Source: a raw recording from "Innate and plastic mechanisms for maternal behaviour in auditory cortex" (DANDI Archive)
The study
Mouse pups away from the nest emit ultrasonic distress calls, and virgin females can learn to retrieve them while co-housed with a mother and litter. The authors imaged calcium in excitatory or inhibitory auditory cortex neurons of female mice while playing pure tones, pup calls, or calls morphed to be faster or slower, to ask how much of the cortex's sensitivity to pup calls is innate and how experience shapes it.

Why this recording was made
It is one of many in the collection, not chosen for what it shows, and may be uneventful. Mouse EV52 (C57BL/6) is a pup-experienced (co-housed) virgin female; left auditory cortex, in vivo, two-photon. One grey panel shows a calcium indicator (type not recorded) in excitatory neurons; a cell brightens as calcium rises with firing. Pup calls with changed intervals between syllables were played, but sound times are not stored, so no change can be tied to a particular sound. Raw rate about 3.9 frames/s; 59.14 s excerpt (raw frames 248-481 of 2020), 3-frame (0.8 s) running mean, light smoothing, fixed contrast, gamma 0.7. Motion and bleaching are uncorrected, so shifts of the image may be movement. Scale not recorded; view may be rotated or mirrored.

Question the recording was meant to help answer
Do excitatory neurons in an experienced female change brightness while tempo-morphed calls are played, and if so which cells, when and how strongly?

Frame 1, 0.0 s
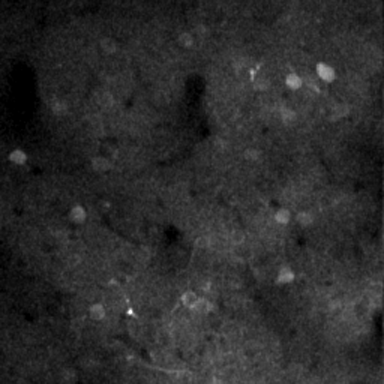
Excitatory neurons of the left auditory cortex sit here in a mesh of dendrites and axons, the neuropil, which gives the diffuse glow between cell bodies. When such a neuron fires, voltage-gated channels admit calcium, the indicator binds it and the soma brightens, then fades over roughly a second or more as calcium is pumped out, so single spikes blur together. The experiment asks whether pup calls with altered intervals between syllables drive these cells in a female that has lived with pups; co-housing may have changed which call tempos they respond to.

At this moment most of the population looks quiet or only dimly labelled. A faint ring-shaped soma in the lower centre, with a process leaving it and a faint neighbour touching it, keeps indicator in its cytoplasm and out of its nucleus, the usual pattern in healthy cells. About eight rounder somata look filled throughout. They may hold calcium left from earlier firing, or carry indicator in the nucleus; in cultured cortical neurons, nuclear build-up of the common indicator GCaMP marks damaged cells (PMC5904127), but the indicator here is not recorded. The small, intense branched spots are probably pieces of neurite holding calcium, though autofluorescent material cannot be excluded. Dark elongated gaps are most likely blood vessels, or their shadows, where no labelled tissue lies. One frame gives only baseline; activity must be judged from change.

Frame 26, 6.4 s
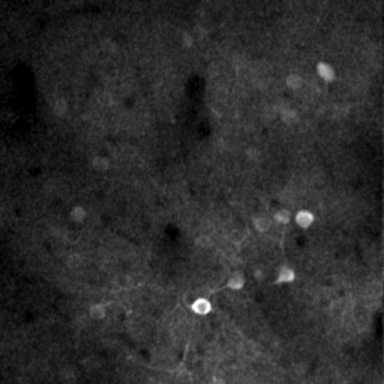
Small, scattered subsets of excitatory neurons fire in two separate episodes while most of the population stays quiet. The first starts at about 1.3 s: by 2 s the mid-left soma has more than doubled in brightness and the right-hand cell of the pair right of centre has tripled, together with a cell at the bottom edge, a smaller rise in the triangular, pyramidal-like neuron, and several lower-left neurites. All then fade over the next 2-3 s.

The second episode begins near 5.1 s. The pair's right-hand cell rises again and peaks at 6.1 s, so it has two calcium transients. A neuron below it, barely visible before, lights up by 5.4 s along with a long process. By 6.4 s the lower-centre neuron has jumped from faint to the brightest cell in view, its rim ahead of its nucleus, probably after a burst of spikes, and the triangular neuron brightens too. The pair's left-hand cell changes little, which argues against a focus shift. Near-synchronous firing could reflect shared drive, from a call or from spontaneous cortical activity; the movie cannot say which.

The left-edge soma and the branched spots, bright at the start, fade over the first few seconds, so they were probably decaying calcium signals in active cells and neurites.

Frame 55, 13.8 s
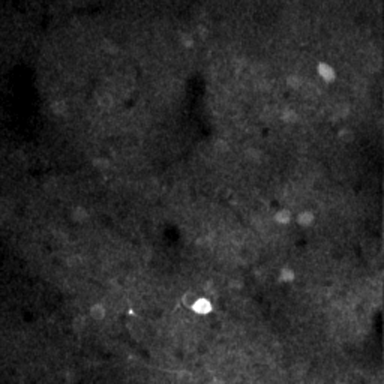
The excitatory neurons take turns: the earlier group's calcium falls while a second, partly overlapping group fires. The very bright lower-centre neuron exceeds the display range from 6.7 s, decays from about 8.5 to 10.2 s, then surges again by 10.8 s. It dips slightly near 13.3 s and is rising once more at 13.8 s, so it probably fires repeated bursts. At the end of its first decay its touching neighbour lights as a ring, peaks at about 10.5 s and loses much of that signal within a second. The triangular neuron rises again and a cell near the right edge switches on at the same time, suggesting shared drive, though no sound can be assigned.

The right-hand cell of the pair peaks near 7.9 s and by 11.3 s has lost about three quarters of its rise, beside a steady partner. It and the bright neuron look ring-like early in a transient and filled later, and the rim also dims first, perhaps because nuclear calcium follows the cytoplasm with a delay.

A small neurite spot beside the lower-left soma lights from about 10.8 s with a thin branch; the branch fades first while the spot still glows, possibly prolonged local calcium. A branched neuron beyond that soma also fires weakly near 8.4 s.

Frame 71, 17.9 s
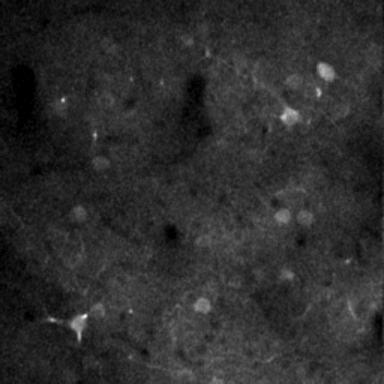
The population first winds down, then a new, scattered set of excitatory neurons fires almost together. The lower-centre neuron completes a small last rise at 14.1 s, then its calcium falls smoothly to 17.9 s with a time constant near 2 s, as expected once bursting stops and calcium is extruded. Meanwhile the mid-left soma has a smaller transient, peaking near 15.6-15.9 s and mostly fading within two seconds, and the neurite spot beside the lower-left soma goes dark by about 16.5 s.

Between 17.2 and 17.9 s, the branched neuron beside the lower-left soma, almost invisible since a weak transient at 8.4 s, lights up through its body and several thick dendrites. A faint neuron at upper right brightens with a long process, and neurite segments glow across the field. Calcium filling dendrites as well as somata suggests strong firing, with spikes probably propagating back into them. Such widespread timing fits shared input, from a call or an internally generated cortical event. A brief focus shift could contribute, but the pair and vessels hardly change.

The upper-right oval soma stays bright and steady throughout, so for it high resting indicator remains plausible.

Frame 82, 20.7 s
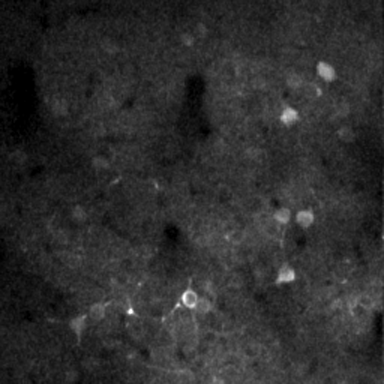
The population hands activity from one group to the next instead of firing as a whole. The upper-right neuron peaks at 18.4-18.7 s with calcium lighting several dendrites; these fade within about a second while its soma stays bright. Thin dendrites probably clear calcium faster because they have more membrane per volume. The branched lower-left neuron peaks at 18.2 s and has lost about two thirds of its rise by 19.5 s.

A left-edge soma fires briefly near 19.2 s, then the right-hand cell of the pair has a small transient peaking at 19.7 s, rim first, again fitting a nuclear lag. Next, the triangular neuron starts rising at 20.2 s, and by 20.7 s the ring-shaped neighbour of the now-dim lower-centre cell flares with its processes. Its dark nucleus suits a fresh transient. These staggered onsets, beside steady cells, argue against a focus shift and fit local recurrent activity or differently timed responses to sound.

The neurite spot beside the lower-left soma relights at about 18.4 s, dips, and strengthens again to a peak near 20.5 s with fine branches, so it is probably an active dendrite, though its parent cell is unclear.

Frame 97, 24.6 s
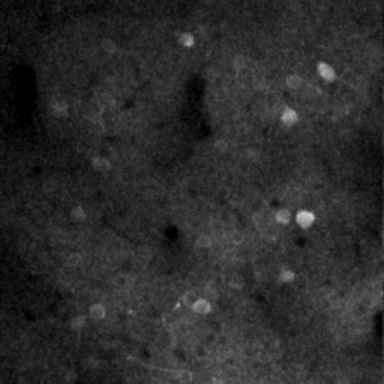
The burst that began at 20.7 s spreads to a few more excitatory neurons, then subsides, and one cell fires alone. By 21.5 s the upper-right neuron surges again with calcium in its dendrites, the lower-centre cell starts a modest rise beside its ring-shaped neighbour, and neurite spots flash across the field. The top-centre neuron follows, brightest around 22.0-22.5 s and then decaying. This sequence over about a second could reflect recurrent excitation or different response latencies to a call.

From 22.0 s the ring-shaped neuron's soma fades faster than its thick process, which stays brightest near a branch point. That weakens my idea that dendrites always clear first; local dendritic calcium may last longer here, or the process may partly belong to another cell.

The right-hand cell of the pair decays until 23.3 s, then jumps by 24.1 s, again rim first and fuller by 24.6 s, beside a steady partner. Its repeated, irregular transients suggest a readily driven cell, but cannot show call tuning.

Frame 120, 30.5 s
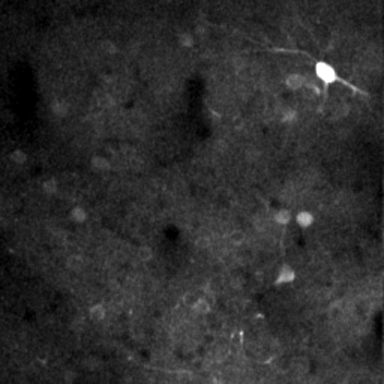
The excitatory neurons fire in turn, ending with an intense burst in the upper-right oval cell. The mid-left neuron flares by 25.6 s with fine processes, as the branched lower-left cell brightens weakly, then decays with a smaller second rise near 28.4 s. The right-hand cell of the pair sinks close to its partner's level by 26.6 s, jumps by 27.6 s, peaks near 28.7 s and declines: another separate transient.

The oval neuron begins rising at 29.2-29.4 s, and from about 30.0 s its soma saturates the display while calcium fills several dendrites. This suggests a strong burst, probably with spikes propagating back into the dendrites and opening calcium channels there. The lower-centre cell also saturated in its earlier bursts, from a dimmer start, so the two cannot be ranked. High resting indicator may explain the oval cell's steady glow, but it clearly does not prevent a large response.

The triangular neuron also brightens by 30.5 s, with a thin process above it that is probably its dendrite, and neurites light up in the lower centre. The pair's steady left-hand cell argues against a focus shift; shared call-evoked or spontaneous drive is possible.

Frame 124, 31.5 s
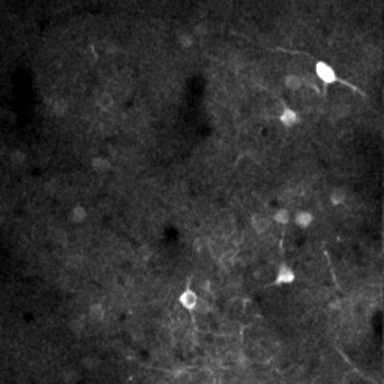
Activity spreads from the oval neuron's burst to several more excitatory cells within about a second, the densest overlap so far. The upper-right neuron just below the oval cell, which led the events at 18 and 21 s, climbs from 30.7 s and shows a process by 31.2 s, and a rounder soma beside the oval cell has a small transient. The triangular cell keeps rising and calcium becomes clearer in its upper dendrite and a basal process. The ring-shaped neighbour of the lower-centre cell is faint at 31.0 s but bright by 31.2 s, with processes above and below. Its dark nucleus again fits a fresh transient, and the lower-centre cell stays dim, so the drive is selective even between touching cells. A soma beyond the pair and several long neurites join by 31.5 s.

The oval soma remains saturated, hiding any further rise or early decay, while its thinner dendrites already fade. Recurrent excitation or staggered responses to a call could produce this sequence. A slight image shift may help reveal some fine neurites, but the pair's steady left-hand cell makes it a poor explanation for the large somatic rises.

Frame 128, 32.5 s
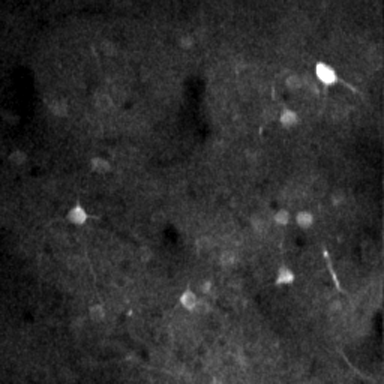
The burst is ending in most of its members while the mid-left excitatory neuron fires late. That cell starts rising at about 32.0 s and is still climbing at 32.5 s, with calcium in short processes at its top and side and, from 32.3 s, in a long thin process below that is probably its own. Its soma looks filled from the start, so rim-first filling is not general here; its nucleus may contain indicator or lie outside the focal plane.

The ring-shaped neuron holds until 31.7 s, then fades, its processes first and its rim faster than its nucleus, which fits slow nuclear clearance. The neurons below the oval cell and beyond the pair also decline, and the triangular cell dims more slowly. The oval soma stays saturated as its dendrites fade.

A neurite below the pair brightens until about 32.0 s and stays bright without a visible soma, so it probably belongs to an out-of-plane cell. The late firing could be relayed through local circuits or be an independent response.

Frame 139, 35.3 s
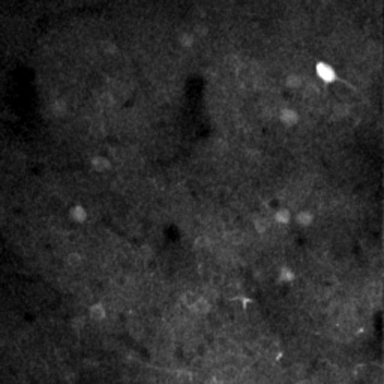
The burst winds down while two new sites become active. The mid-left excitatory neuron peaks near 32.5 s, loses the signal in its processes within about a second, and its soma then dims gradually. The ring-shaped neuron falls to its lower-centre neighbour's level by about 33.5 s, and the triangular cell declines more slowly. The bright neurite below the pair nearly vanishes by 34.3 s, consistent with fast calcium clearance in a small volume.

Meanwhile, a three-armed neurite is faint at 33.0 s, bright by 33.5 s, strongest around 33.8-34.3 s and fading by 35.3 s. No soma joins it, so it is probably a dendritic branch point of an out-of-plane cell, lit by back-propagating spikes or a local dendritic event. A neuron left of the pair rises over the same period, peaks near 34.3 s and decays, so the two may share input.

The oval soma stays saturated although its dendrites have dimmed. Continued firing or slow decay from very high indicator signal could explain that.

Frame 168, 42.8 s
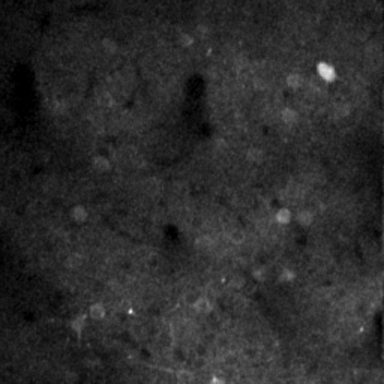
The population enters its quietest stretch since the burst, as most excitatory neurons clear calcium with little new somatic firing. The oval neuron's soma leaves display saturation at about 37 s and then fades slowly, with a time constant of several seconds where most other somata here take about 1-4 s; its process fades by about 40 s. Dendrites that have dimmed while the soma stays bright favour slow somatic clearance over continued strong bursting. Abundant indicator probably buffers its calcium and prolongs the signal, and a small bump near 40.5 s may reflect a few added spikes. The mid-left neuron, the upper-right neuron below the oval one and the right-hand cell of the pair also sink, while the pair's left-hand cell stays steady, so bleaching or focus alone does not explain the decline.

The branched lower-left neuron still responds weakly, near 38.7 s and again at 42.8 s, and a left-edge soma has a brief transient peaking at 39.4 s. The three-armed neurite is almost dark by 37.9 s. Isolated neurites light near 40.5 s, and a cell at the bottom edge flares at 41.7 s. From about 41.0 s the neurite beside the lower-left soma lights along its length; by 42.8 s only its bright spot remains, supporting a dendrite with a locally persistent calcium site.

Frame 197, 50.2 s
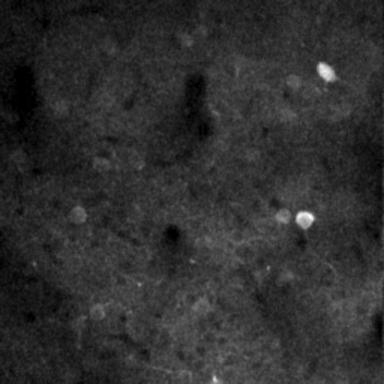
The excitatory population stays sparse until two strongly driven neurons break the lull one after the other. The oval neuron, fading until 46.6 s, jumps by 47.1 s and briefly reaches display saturation at 47.6 s with processes visible again, then fades. That suggests a new burst, so clearance alone no longer explains its long glow. The right-hand cell of the pair is at its lowest level so far at 47.6 s, then by 48.9 s glows as a bright rim around a darker nucleus, with a short process below; rim and nucleus are level by about 50 s, and a second rise begins at 50.2 s. This is its clearest rim-first transient yet, fitting calcium entry at the membrane during a burst and a later rise in the nucleus. Its left-hand partner holds nearly steady, so a general focus gain cannot explain the jump. A thin neurite beyond the cell also appears by 50.2 s, possibly its dendrite.

Near the right edge, neurites flare from about 43.5 to 46 s and fade by 46.6 s without a clear soma. The spot beside the lower-left soma fades to baseline over about 3 s, so its calcium elevation since 41 s was prolonged but reversible.

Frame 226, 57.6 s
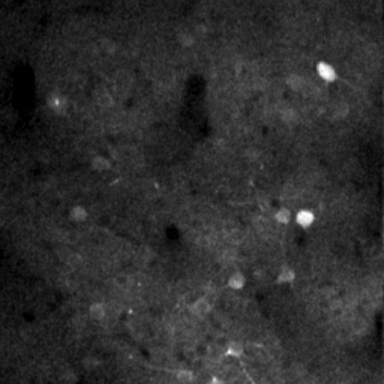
Three episodes of sparse excitatory firing follow one another. At 50.4-50.9 s the mid-left soma roughly triples in brightness while beaded neurites light around the branched lower-left neuron, a bottom-edge cell flares and the pair's right-hand cell climbs further; that cell rises once more at 52.5 s. From 53.0 s the oval neuron surges back into saturation with calcium in its dendrites, and the dendritic spot near the lower-left soma relights with fine branches, so that site can be reactivated. Long lower-left neurites follow at 55.0 s without a clear parent soma.

The third episode is the strongest. The pair's right-hand cell, still above its partner at 55.0 s, saturates the display by 55.8 s. The neuron below the pair that fired near 5.5 s, unseen at 55.0 s, lights up alongside it with processes, as do a soma near the bottom edge and the mid-left cell. These dim by 57.6 s, processes faster, while a further neuron near the bottom edge lights at its base with a long process, and a small spot flashes on a faint soma beside the left vessel. The left-hand partner brightens by about a quarter, perhaps glow from its saturated neighbour, but static cells elsewhere stay equally sharp, so a focus shift is unlikely. Shared drive from a call or spontaneous cortical activity is likely, but unresolved.

The right-hand cell looks filled this time, because leftover nuclear calcium masks the rim; the rim still gains more than the nucleus at the onset.

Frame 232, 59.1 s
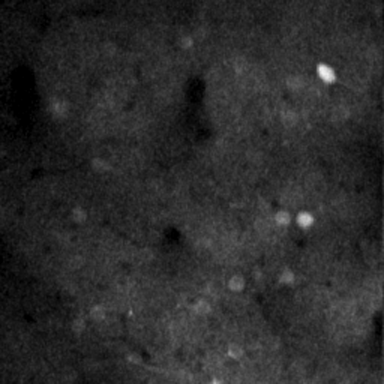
The third episode is ending, with one last neuron just past its peak. The cell near the bottom edge that lit at its base peaks at about 57.9 s; its long process is lost by 58.6 s, and what remains is a round soma that keeps fading, so the bright three-cornered site was the base of this neuron, where its dendrites leave, and not an isolated branch point. The pair's right-hand cell leaves display saturation at about 58 s and dims smoothly but stays well above its partner, as expected when bursting stops and calcium is pumped out over seconds. The triangular neuron and the rounder soma to its left sink more gently. The spot beside the left vessel peaks near 57.6 s and has almost disappeared by 59.1 s, leaving a faint, soma-like glow. The oval neuron remains very bright, with only a trace of its process, fitting its slow recovery after earlier surges.

Small neurites have high membrane area per volume, so they probably clear calcium fastest. However, the tissue shifts slightly in the last half second and the vessel outlines change, so a small focus change may also hide thin processes; thick somata tolerate such defocus better than fine neurites.

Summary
Excitatory auditory cortex neurons admit calcium through voltage-gated channels when they spike. The indicator reports this as a fast brightening of the soma, often of dendrites too, then a slower fade as calcium is cleared. Over 59 s, small, changing subsets fired while most labelled cells stayed dim. The mid-left neuron, the pair's right-hand cell and several neurites fired together at 1.5-2 s, and the lower-centre neuron burst repeatedly from 6 to 14 s. At 17.9 s the branched lower-left and upper-right neurons lit together, with their dendrites. Staggered activity followed at 20-25 s. The densest overlap came at 29.4-32.5 s: the oval neuron saturated the display, joined by the triangular, ring-shaped and upper-right neurons and several neurites, and the mid-left neuron fired last. The population then fell quiet, and by 42.8 s little but the oval cell remained very bright. Further episodes came at 50.5, 53 and 55.8 s, and the last was fading at 59.1 s. Onsets in different somata coincided more often than expected if each cell fired independently, so shared input or local recurrent excitation is likely. Layer 2/3 neurons of auditory cortex also show correlated ensembles without any sound (PMC6737089).

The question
The movie answers partly. Excitatory neurons clearly change brightness: the oval cell (saturated from 30 to 37 s, surging again at 47.6 and 53 s), the lower-centre cell (saturated at 6.7 and 10.8 s), the pair's right-hand cell (at least nine transients, including 2.0, 28.7, 50.7 and 56.3 s), the mid-left cell (six main transients), the ring-shaped and triangular cells (31.7 s), and the branched lower-left cell (18.2 s). Responses range from weak to beyond the display range, so the largest are underestimated and strength can only be ranked roughly. Without sound times, none can be called a call response, and tempo preference cannot be judged. With one experienced animal, effects of experience cannot be tested. Uncorrected motion is small here, about one picture element, but leaves changes in thin neurites uncertain.

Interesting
1. The pair's right-hand cell brightened at its rim before its nucleus in most transients, clearest at 48.9 s, and dimmed at the rim first. Nuclear calcium may lag and clear slowly, which could matter for activity-dependent gene expression. In cultured hippocampal neurons the nuclear envelope caused no measurable delay (PMC1950097), so diffusion across the soma, or slower indicator in the nucleus, may be the reason. The order is fairly certain, the cause is not. Separate nuclear- and cytosol-targeted indicators, imaged faster, would test it.

2. A tiny spot beside the lower-left soma was bright at 0.0 s, relit near 11, 18-20, 41 and 53.5 s, and sometimes outlasted its surrounding branch. It could be a dendritic site with repeated local calcium entry or release. The recurrence is certain, the mechanism a guess. Volume imaging to find the parent cell, plus glutamate imaging or NMDA-receptor block, would help.

3. The oval neuron's signal fell with a time constant of about 6-10 s after its burst, against about 1-4 s in most others, and its dendrites dimmed long before its soma. In another recording of the same field the same cell again faded over more than ten seconds, so this is probably a property of the cell. Heavy indicator buffering fits best, though the later surges show that it also fired again. In mice trained on a sound, about 5% of layer 2/3 auditory neurons answer it with prolonged bursts (PMC7459331); whether this cell is similar cannot be told without sound times. Targeted electrical recording during imaging would separate these.

